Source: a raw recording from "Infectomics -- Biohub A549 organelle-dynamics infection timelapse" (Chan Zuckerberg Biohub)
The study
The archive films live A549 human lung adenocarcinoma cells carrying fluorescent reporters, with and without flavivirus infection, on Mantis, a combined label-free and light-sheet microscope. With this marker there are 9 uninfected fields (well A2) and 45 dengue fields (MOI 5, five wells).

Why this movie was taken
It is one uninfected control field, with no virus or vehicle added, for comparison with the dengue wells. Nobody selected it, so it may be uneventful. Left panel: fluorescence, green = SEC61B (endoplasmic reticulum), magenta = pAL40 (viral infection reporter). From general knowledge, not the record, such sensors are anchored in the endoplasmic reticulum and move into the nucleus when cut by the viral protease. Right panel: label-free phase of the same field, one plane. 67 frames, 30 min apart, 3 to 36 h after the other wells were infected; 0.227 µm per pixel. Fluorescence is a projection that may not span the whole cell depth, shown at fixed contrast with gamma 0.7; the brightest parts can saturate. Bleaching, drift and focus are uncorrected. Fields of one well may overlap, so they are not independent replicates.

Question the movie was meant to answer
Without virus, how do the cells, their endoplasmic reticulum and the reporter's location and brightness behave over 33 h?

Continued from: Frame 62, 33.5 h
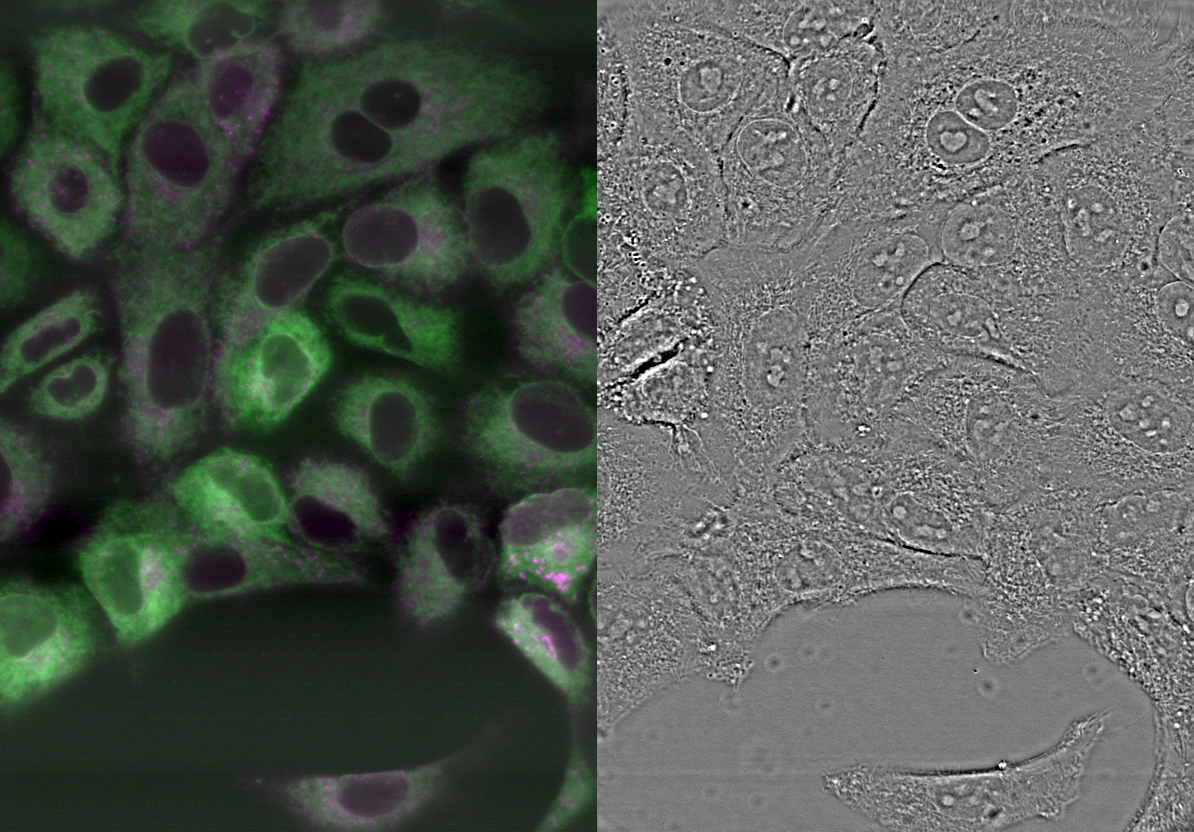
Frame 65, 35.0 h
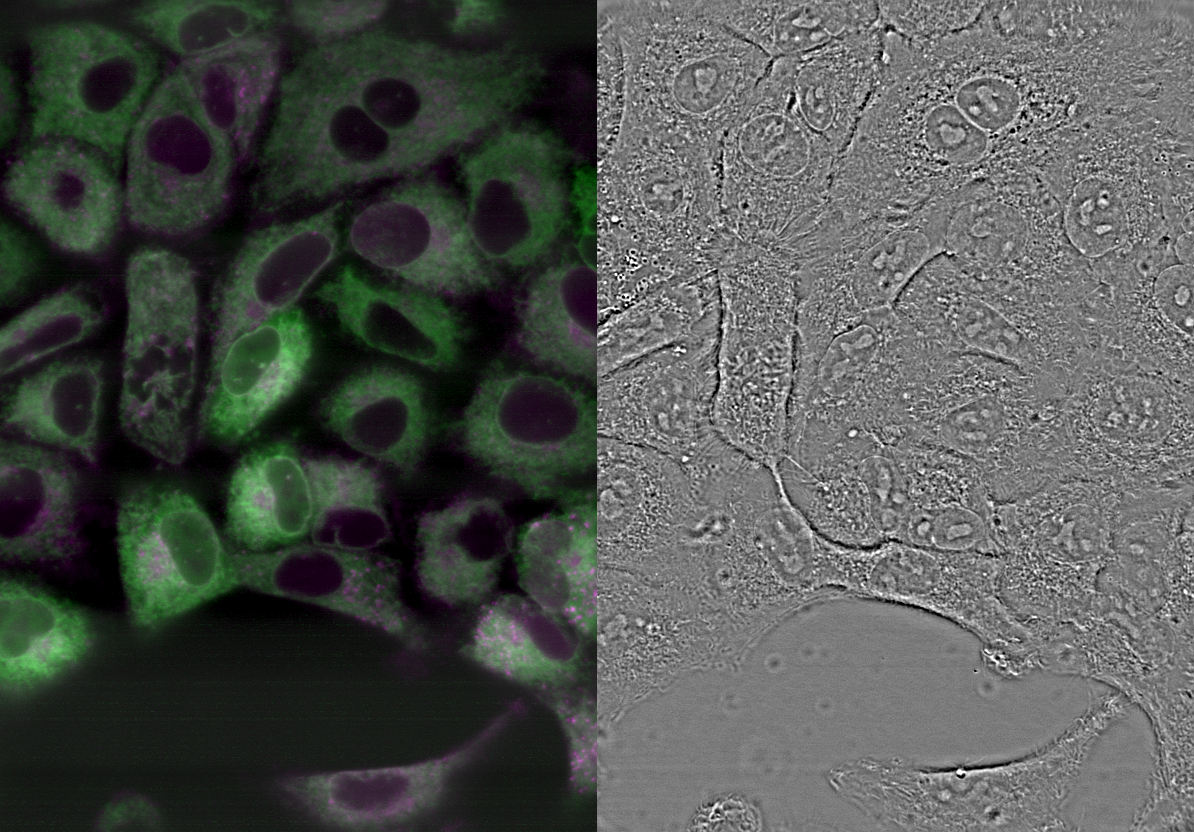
A further A549 cell has just entered mitosis, and it gives the clearest view yet of nuclear-envelope breakdown. The tall cell left of the central bright daughter has a smooth, unlobed nucleus at 34.5 h. By 35.0 h its rim is gone and SEC61B-positive ER threads an irregular SEC61B-poor region, probably prometaphase chromosomes. The cell has narrowed, leaving retraction fibres, but is still elongated. This again puts breakdown before full rounding and mitotic entry without clefting.

The left-edge daughters respread and their folded nuclei open into broader shapes, supporting post-mitotic fold smoothing. In the bright daughters, small SEC61B spots remain inside or over otherwise smooth nuclei, perhaps residual envelope invaginations. Two neighbouring interphase nuclei instead become more indented.

The reporter-diffuse daughter's nucleus is now clearly dimmer than its cytoplasm, at about half its level, with the puncta gathered beside it; no nuclear rise is clear in any cell. The brightest right-edge puncta dim or move out of view. A rounded, granular cell appears at the lower edge, its state uncertain.

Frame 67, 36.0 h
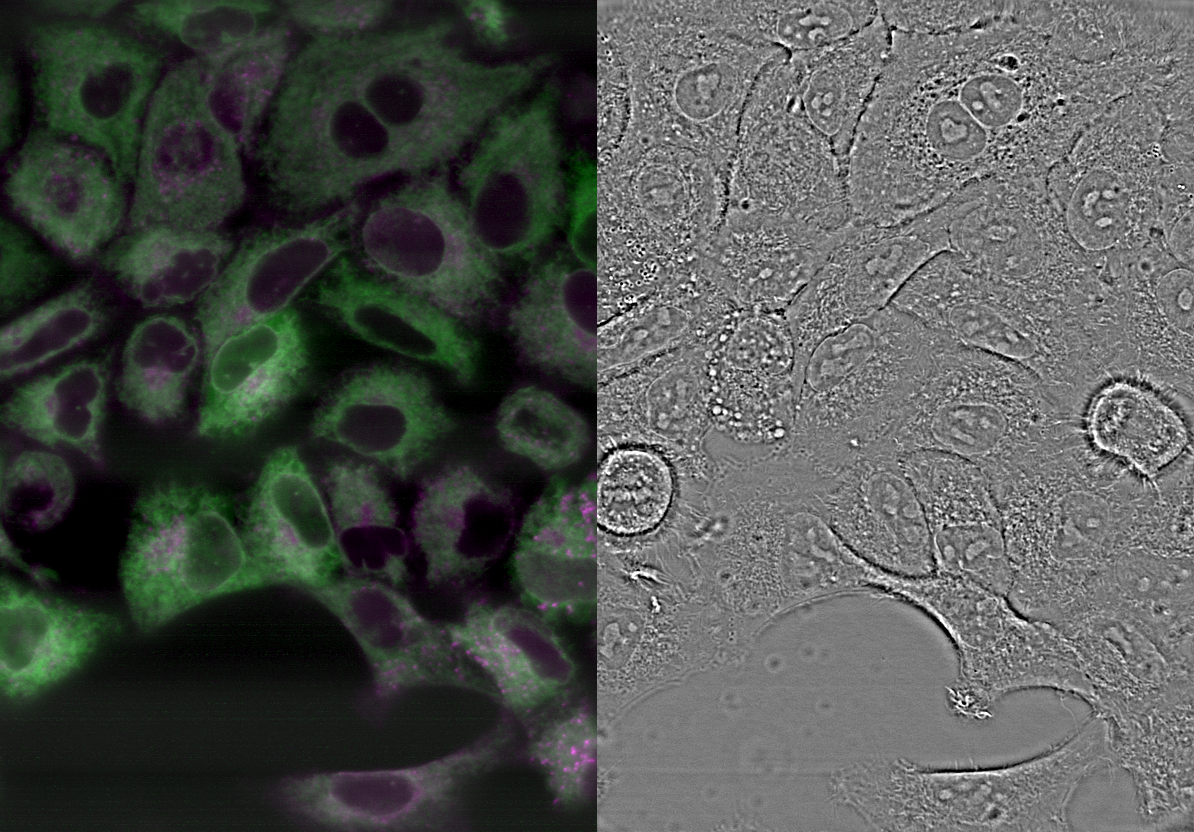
The uninfected culture ends in active proliferation. The tall cell's ER-threaded centre at 35.0 h was indeed mitotic: it has two round daughters by 35.5 h and re-formed, folded nuclei by 36.0 h, with reporter puncta beside the lower one. Since it was itself born at 12.0 h, its cycle lasted about 23.5 h. Two more A549 cells round up by 36.0 h. The one near the right edge loses its smooth nuclear outline by 35.5 h while still spread, then rounds onto retraction fibres; the left-edge cell still has a nucleus at 35.5 h. A flat upper-left cell loses its nuclear rim and nucleoli as ER and reporter puncta enter the region, probably prometaphase. This could briefly resemble nuclear reporter.

The free-edge cell shifts along the gap, leaving the bright daughters to border it. Right-edge puncta brighten again, so their dimming was probably movement or focus.

Without virus, ER remodelling here tracks division and migration. Reporter stays cytoplasmic and mostly punctate to the end: the measurable interphase nuclei, including the reporter-diffuse daughter's, hold about 0.4 and at most 0.6 of their cytoplasmic signal, a low background rather than activation.

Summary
The A549 cells remain a healthy, proliferating, motile epithelial culture. SEC61B-marked ER fills the cytoplasm and continues into the nuclear envelope, so it changes shape whenever a cell moves or divides. At 3.0 h the field holds scattered interphase cells. Sixteen clear divisions follow, at 6.5–19.5 h and 26.5–35.5 h, with two more probable ones at the field edges (24.0–24.5 and 32.0–32.5 h), and several cells are in mitosis at 36.0 h. Four cells can be followed from birth to division: the two bright sisters born at 6.5 h take about 24 and 25.5 h, a left-edge cell 22.5 h and the tall cell 23.5 h. With cycles this long, cells born in the first wave cannot return before about 29 h, which may help explain the lull at 20–26 h, though chance in a small field could too. Mitotic cells can lose the nuclear rim before fully rounding (clearest at 35.0 h), and ER surrounds the chromosome region. Daughters re-form SEC61B-lined nuclei within about 30–60 minutes; these are often folded and later smooth out. Between divisions, cells ruffle, migrate and shrink the open substrate from a little under half of the field to roughly an eighth, without closing it. Reporter puncta travel and regroup beside nuclei, probably along microtubules. No death is clearly seen.

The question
The movie answers most of it. Cells divide and migrate, ER remodelling follows those activities, and reporter stays cytoplasmic and mainly punctate. Interphase nuclei hold about a third of their cytoplasmic reporter level (medians 0.3–0.4, maxima about 0.6) from 3.0 to 35.5 h, with no upward trend beyond that range. One daughter's nucleus looks reporter-positive at 27.5–32 h, but puncta lie over it; once they slide aside at 33.0–33.5 h it is as dark as others. In one dengue field of this experiment, most measured nuclei exceed their cytoplasm by 12.5 h, so the uninfected background is not easily confused with infection. That agrees with a published ER-anchored dengue reporter, whose nuclear signal did not rise in uninfected cells (PMC9640912). Brightness does fall: the strongest SEC61B signal and individual puncta drop by about half over 33 h, as they do in another field of this well. The binucleate cell, which never divides, falls to about half by 12.5 h and a third by 36.0 h, so dilution by division cannot explain every case; bleaching, spreading or lower expression could. A background step at 34.0 h weakens late comparisons. One field cannot give the false-positive rate.

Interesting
1. Interphase nuclei repeatedly cleft and smooth around perinuclear organelles (11.0 versus 19.5 h). Centrosomal microtubule forces or a soft lamina could explain this. The reversibility is well supported, the cause is not. Test: image lamin, centrosome and microtubules live, then inhibit dynein or depolymerise microtubules.

2. The binucleate cell never divides while its neighbours do, and its SEC61B-poor bodies enlarge, disappear and return as small phase-dark ones. It may have arrested after failed cytokinesis, with endolysosomal fusion and fission. Non-division is clear; arrest and vacuole identity are guesses from one cell. Test: follow many binucleate cells with a cell-cycle sensor and p21 staining; label LAMP1 and lipid droplets, and inhibit PIKfyve.

3. Uncut reporter gathers in puncta that cluster at the nucleus and, in a small post-mitotic cell, can lie over it for hours (27.5–32 h). These may be lysosomes or Golgi-associated compartments holding reporter that has left the ER. The overlap is well supported, the organelle is a guess. Test: label LAMP1 and a Golgi marker, image in three dimensions, and see whether blocking lysosomal degradation changes the puncta.

